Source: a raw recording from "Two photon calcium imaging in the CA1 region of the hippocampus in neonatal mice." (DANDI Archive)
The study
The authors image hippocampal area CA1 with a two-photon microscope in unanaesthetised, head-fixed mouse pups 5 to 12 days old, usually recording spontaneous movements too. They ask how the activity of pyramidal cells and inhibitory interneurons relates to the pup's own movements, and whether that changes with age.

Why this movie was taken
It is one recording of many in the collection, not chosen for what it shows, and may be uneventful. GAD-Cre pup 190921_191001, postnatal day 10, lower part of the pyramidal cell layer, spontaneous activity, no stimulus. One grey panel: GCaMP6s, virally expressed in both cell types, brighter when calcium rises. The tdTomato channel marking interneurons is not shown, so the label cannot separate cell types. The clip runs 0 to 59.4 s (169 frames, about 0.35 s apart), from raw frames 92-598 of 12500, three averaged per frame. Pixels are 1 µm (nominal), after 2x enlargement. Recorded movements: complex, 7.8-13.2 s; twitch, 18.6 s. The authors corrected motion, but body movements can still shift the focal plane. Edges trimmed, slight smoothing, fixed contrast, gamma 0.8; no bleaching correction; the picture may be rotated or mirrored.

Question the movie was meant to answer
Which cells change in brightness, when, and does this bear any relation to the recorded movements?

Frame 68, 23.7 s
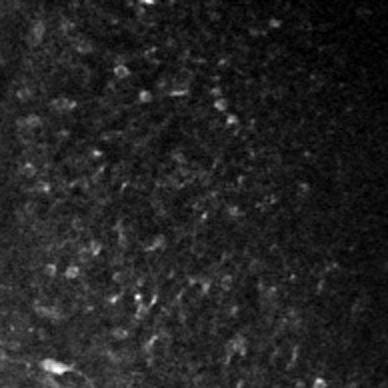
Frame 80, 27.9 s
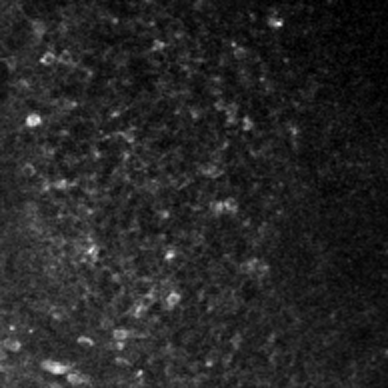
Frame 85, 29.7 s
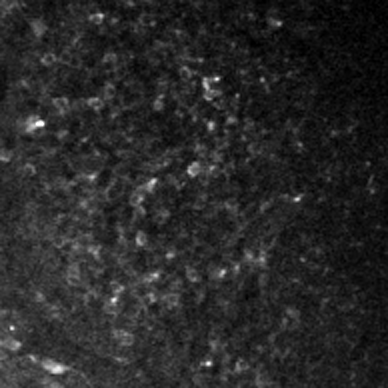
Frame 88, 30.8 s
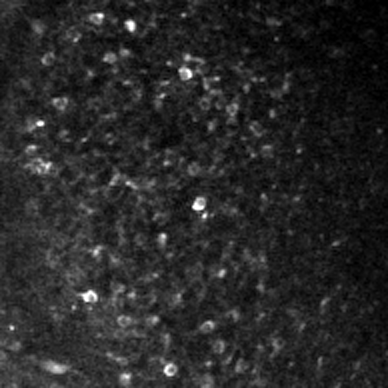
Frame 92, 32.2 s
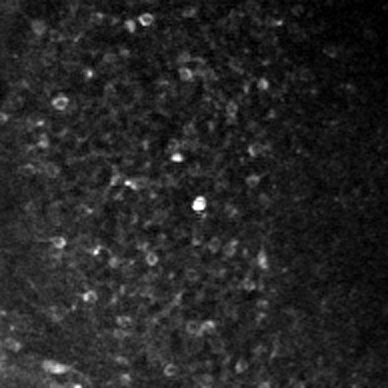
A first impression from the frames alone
Three neurons recur together about 10-12 s apart, two of them in the same order. In the frames, the left member of the lower-left pair is bright alone at 21.9 s. It is fading as the right member is on at 23.7 s, and the left ring farther up is bright by 25.5 s. The left member is bright again at 33.9 s, and by 35.4 s it is faint while the right member and the ring farther up are both bright. Each cell returns at the same position within a pixel or so, which the notes did not link. Inference: this could be a recurring early assembly or a short ordered sequence under shared drive. The upper ring's order relative to the right member is not the same both times, and two repeats in such active tissue could be chance.

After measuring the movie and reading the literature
Three neurons re-fire together, as chance would allow
Three neurons in a ten-day-old mouse's hippocampus light up close together twice about eleven seconds apart, but the bursts around them re-use no more of the same cells than chance predicts, so one minute gives no evidence of a dedicated team or sequence, although a group of only three could not have been detected.

First, the limits. The decisive test, lags across all 12,500 raw frames, could not be run on this 507-frame excerpt. My two-burst overlap test would catch a planted ten-cell assembly 85% of the time but a three-cell one only 11%. A trio is therefore unsupported, not excluded.

What is seen: two neighbouring ring-shaped neurons and a third farther up brighten close together twice. A rises at 21.2 s and near 33.7 s; B peaks at 23.7 and 35.4 s; C at 24.4 and 35.0-35.4 s. All 3 of 3 are the same cells each time, with footprints correlating 0.93-0.95. Lateral shift never exceeds 0.3 px, and the focus index dips far less than in the recorded movement. A leads in 2 of 2 episodes, while B and C swap places. Outside the episodes, each of the three also fires without the others.

The field bursts around 24, 30 and 35 s. B joins all three, C two; A fires before threshold is crossed, so bursts do not explain its lead. With every event time and each cell's event count preserved, the 24 and 35 s bursts share 8 cells against 6.8 expected (p=0.34), and the four main bursts 45 against 45.4 (p=0.57); none of the 6 movies shows excess re-use. Only 2 of 288 cells, A among them, precede both episodes, against 1.4 expected (p=0.40).

What runs the other way: A's ordered repeat has a post-hoc single-triplet probability of 0.002, among 804,440 triplets. Recurring pairs are slightly too many in this movie, 1486 against 1314 (p=0.04), and lead triplets 5145 against 3484 (p=0.02), weakening to p=0.08 and 0.04 with stricter merging; the P6 movie is similar (p=0.06-0.09), the other four are not. Cruder nulls gave stronger excess. The share keeping its order is unremarkable in 6 of 6 movies (here 0.597 against 0.589), so the surplus is not evidence of sequence. It may be weak coupling or split regions.

Processing: averaging three frames sets 0.35 s resolution, so the second B/C order rests on one frame; display saturation limits C's peak; motion correction could not create separate, sharply rising rings. A one-minute excerpt makes two repeats easy to over-read.

No movement is annotated after 18.6 s. What drives the bursts is untested. The source reports population bursts and increasing immobility-linked activity. The nearest paper opened, PMC9762703, reports virtually random recruitment and few motifs at P10-12. Nothing is left as new beyond this one example.

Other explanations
1. Dedicated small assembly or ordered sequence, about 8%. For: A leads 2 of 2; post-hoc single-triplet circular shift P=0.002 ordered, 0.035 any order. Against: chosen by eye among 804,440 triplets, B and C swap order, lag changes, each cell also fires alone. Not excluded at size three.
2. Weak pairwise co-activity above chance (cell-specific coupling or latency), about 12%. For: recurring-pair surplus, p=0.04-0.08 here and 0.08-0.09 in rec_15974680. Against: absent in the other 4 movies (p 0.13-1.0 for pairs); split ROIs remain possible.
3. Focal excursion, about 2%. Against: shift at most 0.3 px, dips much smaller than the movement control. The small dips at the bursts run against a perfectly still plane, though activity can cause them.
4. Movement drive, about 3%. Against: no movement annotated after 18.6 s; completeness of annotation unchecked. A's 11.0 s event does fall within a movement.
5. Neighbour or process counted as the cell: not so for the six key events, separate rings with stable footprints; true of B at 38.5 s.

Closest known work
PMC9762703 (opened in passages), the nearest: in vivo two-photon calcium imaging of CA1 pyramidal cells at P3-4, P10-12 and P17-19; network bursts recruit cells in a virtually random manner, pairwise correlations are low, motifs are fewest at P11 (2.5 per field) but not zero. Same: area, age, bursts, near-chance re-use. Differs: Emx1+ cells only, many recordings under nitrous oxide, longer recordings, co-activity motifs rather than ordered lags. What is left as new here: nothing beyond the individual example.
PMC9363116 (opened): same dataset, bursts, no recurring-triplet analysis found.
PMC6408330 (opened in passages): ordered replay emerges gradually P17-P32 in rats, by electrophysiology.
PMC7438055 (opened in passages): same group's inference tool; assembly detection on barrel cortex data.
PMC11438871 (not opened, search result): rat hippocampal sequential assemblies after altered rearing.

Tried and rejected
Not possible: the decisive test, lags over all 12,500 raw frames; only 507 are available. Cell type: no tdTomato channel.
Circular shift as sole null: lead triplets 3687 against 1289, rejected because it destroys bursts.
Event-swap null on unmerged ROIs: the main movie exceeded it for pairs (673, 375-560) and triplets (2955, 826-1821); the P6 (rec_15974680) and P7 (rec_15974734) movies also exceeded it for pairs. Rejected because it lets a cell fire twice in one burst and keeps split ROIs.
Bin-based null: in the main movie recurring pairs 1486 against membership null 1050-1454 and lead triplets 5175 against 1926-4317; P6 also above on pairs and triplets. Superseded by the event-exchange null keeping exact times and counts, where the surplus shrinks but does not vanish.
Hypergeometric overlap, 8 against 8.5, and 45 against 56.6 pooled: biased high in its expectation because cells have few events; replaced by a check. Under it, single burst pairs passed p<0.05 in 1 of 28 here and 1 in some other movies, uncorrected.
ROIs are automatic; A, B and C were recovered at the right times as a positive control.

